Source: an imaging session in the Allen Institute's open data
# Rewards without detectable learning: upper motor cortex marks the drink while the conditioned neuron stays as it was

For 18 minutes, one neuron in a mouse's motor cortex controlled a water spout. The mouse collected 35 rewards in 75 trials, which looks like partial mastery. But the neuron's spontaneous activity would have earned about as much. Its threshold lay so close to the noise that the spout crept forward on every trial, and a third of the rewards needed only weak activity from the cell.

The session therefore shows what this circuit does when water comes largely by luck. The tissue became active as the spout approached. Many cells then fell quiet while the mouse drank. One neuron did the opposite, starting more than a second into the drink and peaking toward its end. That neuron, which had no say over the spout, gave the largest reward-related response of any cell recorded.

## The circuit and the task

The cells lay 125 µm deep in primary motor cortex, at the top of layer 2/3, in a female mouse nearly seven months old. Excitatory neurons in this layer combine sensory and motor inputs and pass the result to the output neurons of layer 5. Here they carried GCaMP6s, a protein that brightens when spikes let calcium in. A two-photon microscope followed 25 hand-picked cells about 19 times a second, for almost four minutes before the task and then throughout it. Changes below are percentages of a cell's baseline fluorescence unless stated otherwise.

Each trial began with the spout's withdrawal and a tone. Whenever the fluorescence of one cell, the conditioned neuron, exceeded a threshold, the spout stepped toward the mouth about 0.06 s later. Brighter signals gave faster steps. Nine steps, about 6 mm, within ten seconds made water available for a lick. The threshold stayed fixed throughout.

Mice usually learn this task within minutes. In a study of the same task, success rose by about 23% over 40 trials and the conditioned neuron's activity roughly doubled, while most neighbours changed little (Daie et al., 2026, preprint). How much training this mouse had already had is not recorded.

Each cell's signal also contains a glow from surrounding axons and dendrites. The seven quietest cells serve here as a measure of that shared background, which accounted for most of the apparent agreement between cells: removing it lowered the median pairwise correlation from 0.13 to 0.02.

Unusually, the protocol also scheduled about 2.5 s of light stimulation after every trial, starting 2.3 s after water on rewarded ones. All signals dimmed by about 4% during these periods, too abruptly to reflect calcium. Apart from that, no cell responded detectably after failed trials, where drinking could not confuse the matter. The mouse had been injected with an unnamed virus, but the records do not say whether light reached the brain or what it was meant to act on.

## The conditioned neuron showed no sign of learning

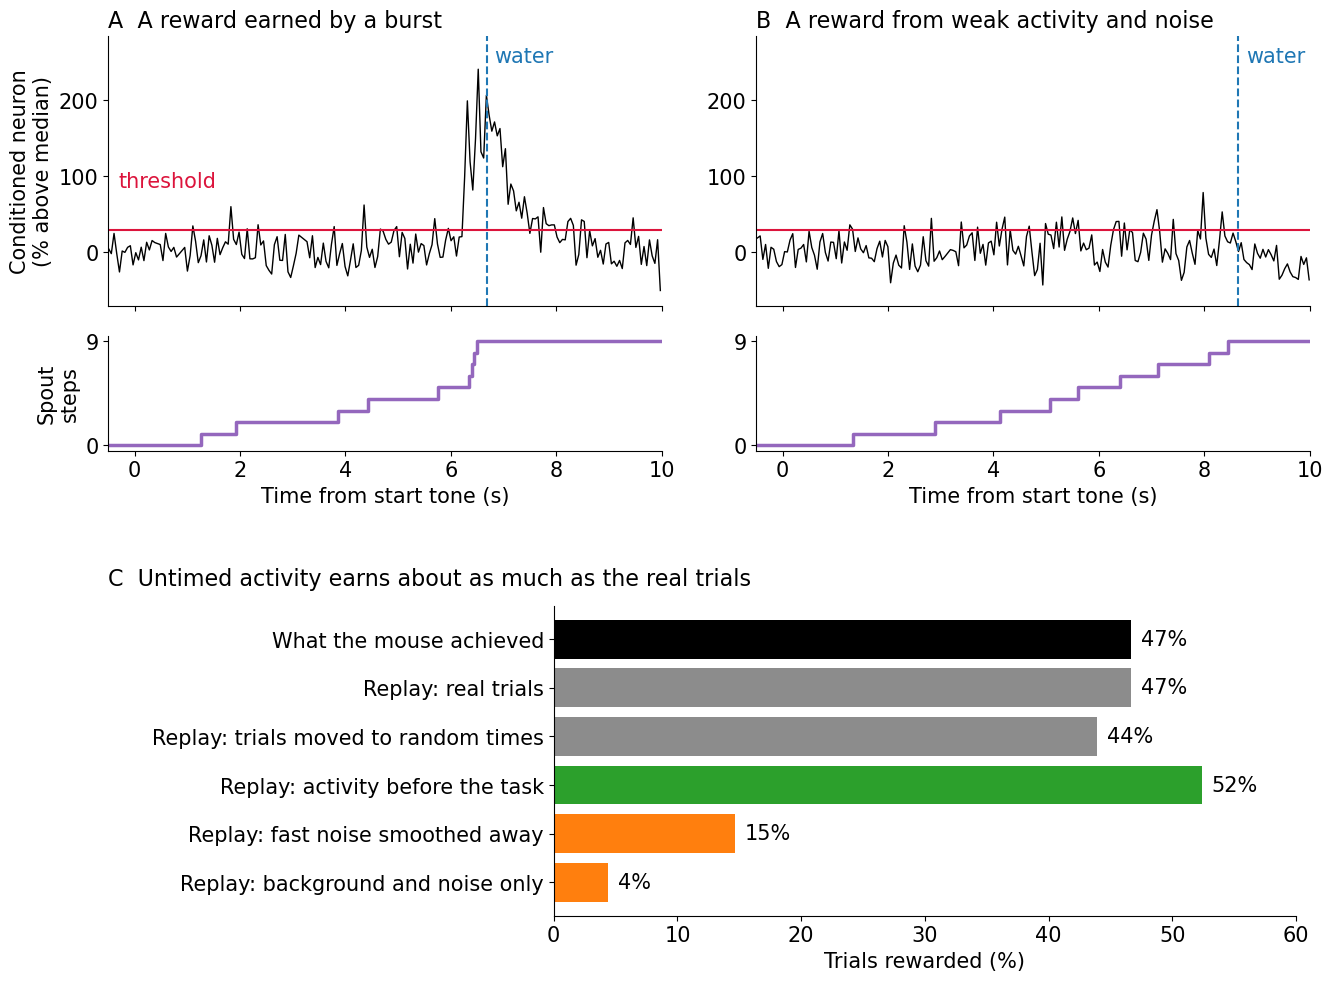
The conditioned neuron was mostly quiet, with occasional bursts, meaning transients that held about 50% or more above its median brightness for several images (panel A). It produced 4.2 bursts a minute before the task and 3.1 a minute during it, with a late increase that was within chance. Its mean brightness differed by less than 2% between the two periods and showed no trend across trials. The three successive blocks of 25 trials yielded 13, 10 and 12 rewards.

Nor did the cell aim its bursts at the times when they counted. The spout was under its control for 56% of the session, and only 24 of its 56 bursts, or 43%, fell in that time. The cell did brighten by 11% after the tone. However, a trial could begin only after the cell had been quiet, which flatters that comparison. Against its session average the rise was 5% and within chance.

Replaying the cell's fluorescence through a model of the spout makes the point directly (panel C). The model matched the real outcome on 73 of 75 trials and gave the same 47% success. With the trials moved to random times it gave 44%, with a chance range of 37 to 51%. Making those trials wait for the cell to fall quiet, as real ones did, gave 41 to 43%, so any benefit of timing came to only three or four rewards. Activity from before the task gave 52%, a rough estimate that owes much to one busy minute. The simplest reading is that the cell went on responding to its usual inputs, and the spout harvested whatever they produced.

## Noise alone could carry the spout about halfway

The threshold stood 30% above the neuron's median brightness. The signal jittered by about 19% from one image to the next, independently of the other cells, as photon noise would. The threshold was thus less than two standard deviations of noise away, and single bright images often triggered a step (panel B). Of all steps, 64% came while the cell's half-second average was below threshold, as did 47% on rewarded trials. Even failed trials advanced a median of five steps out of nine.

Background and noise alone, with no activity from the cell, would have produced between five and six steps per trial but only about 4% success. Conversely, the real signal with its fast jitter smoothed away would have succeeded on only 15% of trials. Most rewards needed both the noise and some contribution from the cell.

The cell still mattered. Of 24 trials containing a burst, 23 were rewarded. So were 12 of the 51 without one, and these took longer, a median of 7.7 s against 5.0 s. The cell was not silent on those 12. It peaked a median of 43% above its usual brightness, just short of a burst, against 19% on failed trials. Weaker firing could have gone unseen, because population imaging misses most single spikes and spike pairs (Huang et al., 2021).

Why the cell did not change is a matter for guesswork. To strengthen the right inputs, the circuit needs feedback that distinguishes useful activity from the rest, and here many steps said little about the cell's firing. Yet mice in the published study learned with an even lower threshold, set at the cell's median brightness (Daie et al., 2026), so a low threshold alone is a poor explanation. The unexplained light periods are another candidate, and one short session could also hide a modest gain.

## The surrounding tissue brightens as the spout approaches

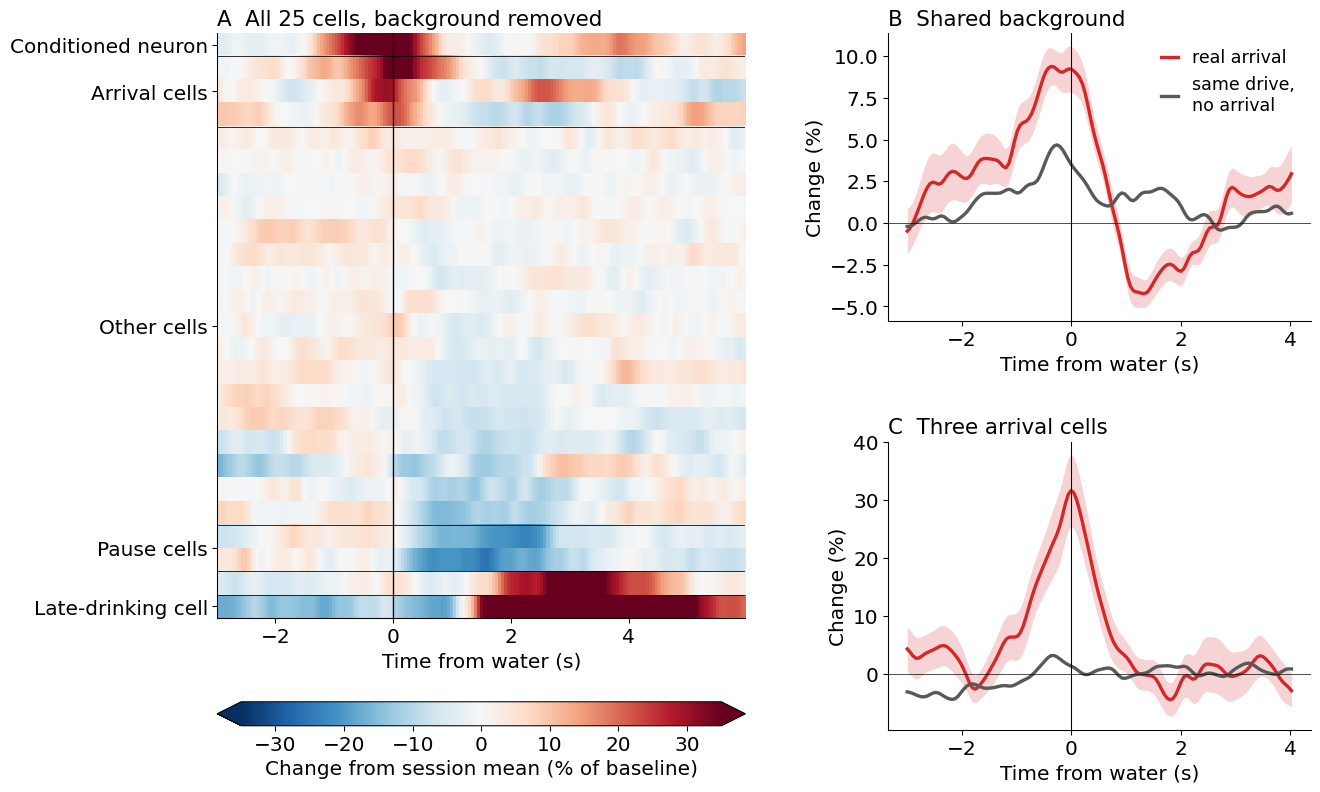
In the second before water, the conditioned neuron stood 50% above its average, as the task all but guarantees. It was not alone: 14 of the other 24 cells also brightened significantly. Most of this was shared background, which rose by 8%. Only three cells rose clearly beyond it, by 14 to 22% (the arrival cells in panel A). They peaked within 0.1 s of the water, slightly after the conditioned neuron, which peaked 0.26 s before it. They were unreliable, giving clear transients on 15, 9 and 8 of the 35 rewards.

Selection could create such a rise, since a bright background helps push the conditioned neuron over threshold. Within the task it seems to explain only a part. At other moments the neuron supplied enough drive for nine steps, yet no reward was at hand. It was equally bright on average at those moments, but the background rose only 3% (grey in panel B), and the arrival cells barely stirred (panel C). Likewise, bursts of the same size came with a 9% rise in background when they moved the spout and 5% when they did not (p = 0.02).

That does not show that the spout caused the rise. The background began climbing about two seconds before the spout arrived and reached its peak just before it did. And the 15 bursts before the task, with no water to earn, also came with a background rise averaging 9%, though it varied widely. A wave of local activity may thus bring the spout in as much as respond to it.

The three cells were not alike. Two favoured real arrivals. The third joined about a quarter of the conditioned neuron's bursts whether or not the spout moved, and did so before the task too. It may share input with the conditioned neuron and borrow its apparent interest in reward from that partnership.

The brain shifted by about 1 µm as the spout arrived, a sign that the mouse was moving. Allowing for the measured shifts reduced the background rise from 8% to 5% and left most of the arrival cells' response intact. Possible drivers are spontaneous movement, touch from the approaching spout, preparation to lick and a surge of arousal, which this recording cannot separate. The start of a trial was much weaker. Tone and spout withdrawal together raised the background by 3%, and no cell reliably exceeded that.

## Two busy cells pause during drinking, and others quieten

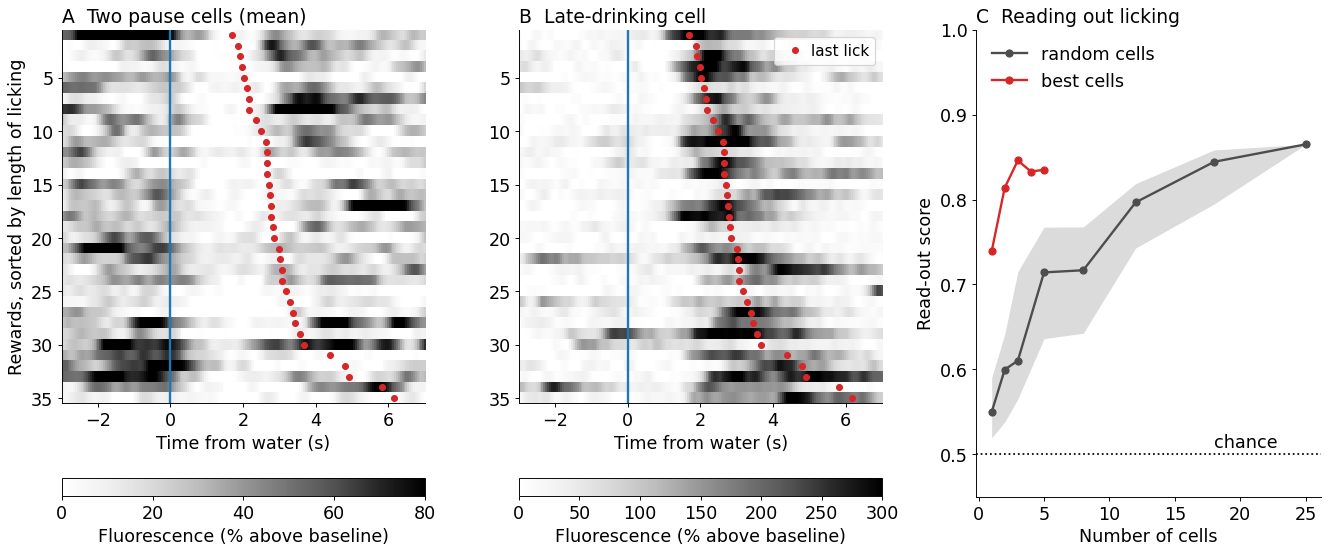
Once water came, the mouse licked about seven times a second for a median of 2.8 s. Despite this vigorous movement, the local circuit became quieter. Between 1 and 2.2 s after water, before any light period began, the background lay 3% below its average. Nine of the 24 unconditioned cells fell significantly further than the background could explain, or six on a stricter allowance for it, most by modest amounts. Only one cell rose.

Two normally busy neurons, the pause cells, showed the effect most clearly (panel A). Over the session they averaged about 25% above baseline. During drinking they sat at 2 to 3%, close to their floor. Each was below its own average on virtually all 35 rewards. Their fall was half complete 0.4 s after water, so, given the slow decay of the indicator, firing must have dropped almost at once. Late in failed trials the same cells remained at 32%. Brain motion did not account for the pause, and the pause did not weaken over the session.

The pair recovered a median of 0.9 s after the last lick, and later when licking lasted longer (rank correlation 0.46, p = 0.006). Yet licking alone may not be the cause. The first signs of recovery came about 2.9 s after water, within the light period, and bore little relation to the length of the bout. In the longest bouts they preceded the last lick. Seventeen brief bouts of licking without a fresh reward produced no further drop, although one of the two cells was already low at those times.

One plausible mechanism is loss of drive. These cells may follow limb or postural movements that stop while the mouse drinks. Active inhibition is another. Reward is known to recruit a class of motor cortex interneurons, the VIP cells, that mainly inhibit other interneurons and so release excitatory cells (reviewed by Lee et al., 2023). If such a release occurred here, it did not show up as widespread firing.

## One neuron marks the late part of the drink

The exception to the quiet was a single late-drinking cell (panel B). It stayed low through the spout's approach and the first several licks. It began to rise about 1.2 s after water and peaked at 2.6 s, with a median rise of about 250%. Its fluorescence climbed by more than 100% after 30 of 35 rewards, but in only 4 of 40 comparable periods at the end of failed trials. Those failed trials had the same light period, and the cell's rise began a second before it, so the light is not the trigger. A second cell had a similar average time course but responded after only 9 rewards.

The late-drinking cell's timing followed the behaviour only loosely. Its peak typically fell near the last lick, but kept at least as close time with the water: the middle half of peaks spanned 0.8 s measured from water and about 1.1 s measured from the last lick. The longer the mouse licked, the later the bulk of the response came (rank correlation about 0.6, p < 0.001), by roughly 0.4 s for each extra second. Its onset, however, was not reliably related to the length of the bout (0.26, p = 0.13). In long bouts the cell started at nearly the usual time and stayed active for longer.

It is therefore neither a simple reward detector nor a precise stop command for the tongue. It also fired occasionally before the task, with no reward on offer. A reasonable guess is that it follows something that begins once the drop has been gathered and continues until the mouth is clear, such as swallowing or a change of posture.

## Three cells report licking almost as well as all 25

These responses make licking readable from the population (panel C). The score is the probability of ranking a half-second with licking above one without, from activity during and just after it, in held-out stretches of the session; 0.5 is chance. All 25 cells together scored 0.87, whereas misaligned data rarely exceeded 0.57. Much of this marks the reward episode, since licks registered only when the spout was within reach. Among moments equally long after water, the score was 0.71.

The information was unevenly spread. A typical single cell scored 0.55, five random cells 0.71 and twelve 0.80. The late-drinking cell alone scored 0.74. Adding one pause cell and the conditioned neuron raised this to 0.85, a level that about 18 random cells only just approached. The three probably work well together because they cover successive phases: the burst that brings the spout within reach, a pause during licking and a large response toward its end. The seven background cells together scored only 0.56, so the shared glow was not the source.

The same population gave no warning of success. Its activity in the two seconds before the tone predicted the trial's outcome with a score of 0.52, no better than chance. That fits rewards that depended on stray bursts and noise.

## What changed was the tongue, and a different neuron

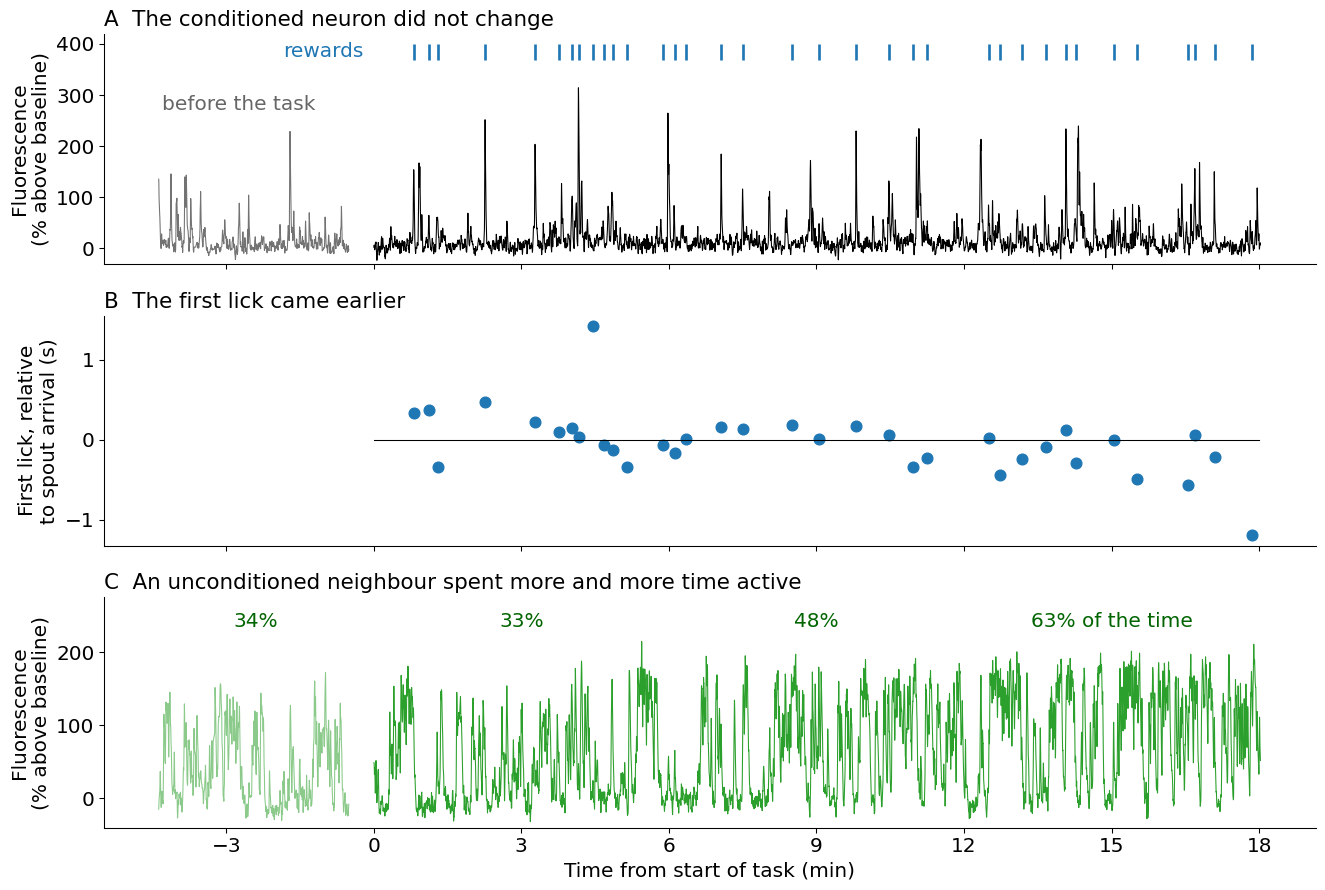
While the conditioned neuron held steady (panel A), the mouse's licking shifted (panel B). Over the first 18 rewards, the tongue first touched the spout a median of 0.12 s after it reached the reward position. Over the last 17, contact came 0.21 s before (rank correlation with reward number −0.55, p < 0.001). The trend survived allowance for how fast the spout made its final steps. It gained the mouse nothing, since water came no sooner after arrival. But it argues against a drowsy or sated animal. The mouse may have been learning to anticipate the spout, or simply reaching further, since the early contacts came with the spout just one step short.

Meanwhile one unconditioned neuron changed in just the way one might have hoped for in the conditioned cell (panel C). It alternated between silence and sustained activity, with active spells lasting a median of 6 s and up to 41 s. It was active 34% of the time before the task, and 33%, 48% and 63% of the time in successive thirds of it. Its activity was nearly unrelated to the conditioned neuron's (correlation 0.04) and did not distinguish successes from failures, so reward is unlikely to have selected it.

The image drifted by about 2 µm, and six other signals showed slow trends up or down, so an optical contribution is possible. However, this cell's floor and ceiling each rose by only about 10% or less. Allowing for that, its active time still climbed from 33% to 59%. A slow change in excitability or in some sustained input is the more likely cause. Had this cell been wired to the spout, the same change could easily have been taken for learning.

## What the session adds

In this one mouse, a small sample of upper layer 2/3 divided each reward into three phases: broad brightening as the spout approached, a pause during drinking, and a strong late response in one cell. That sequence appeared without any detectable conditioning in this session, so reward-locked activity in motor cortex is not in itself evidence that a neuron has been trained. The cells were chosen by hand, and their proportions should not be taken as a census. No pupil, face or limb measurements were available, so the movements and arousal behind each phase remain open questions.

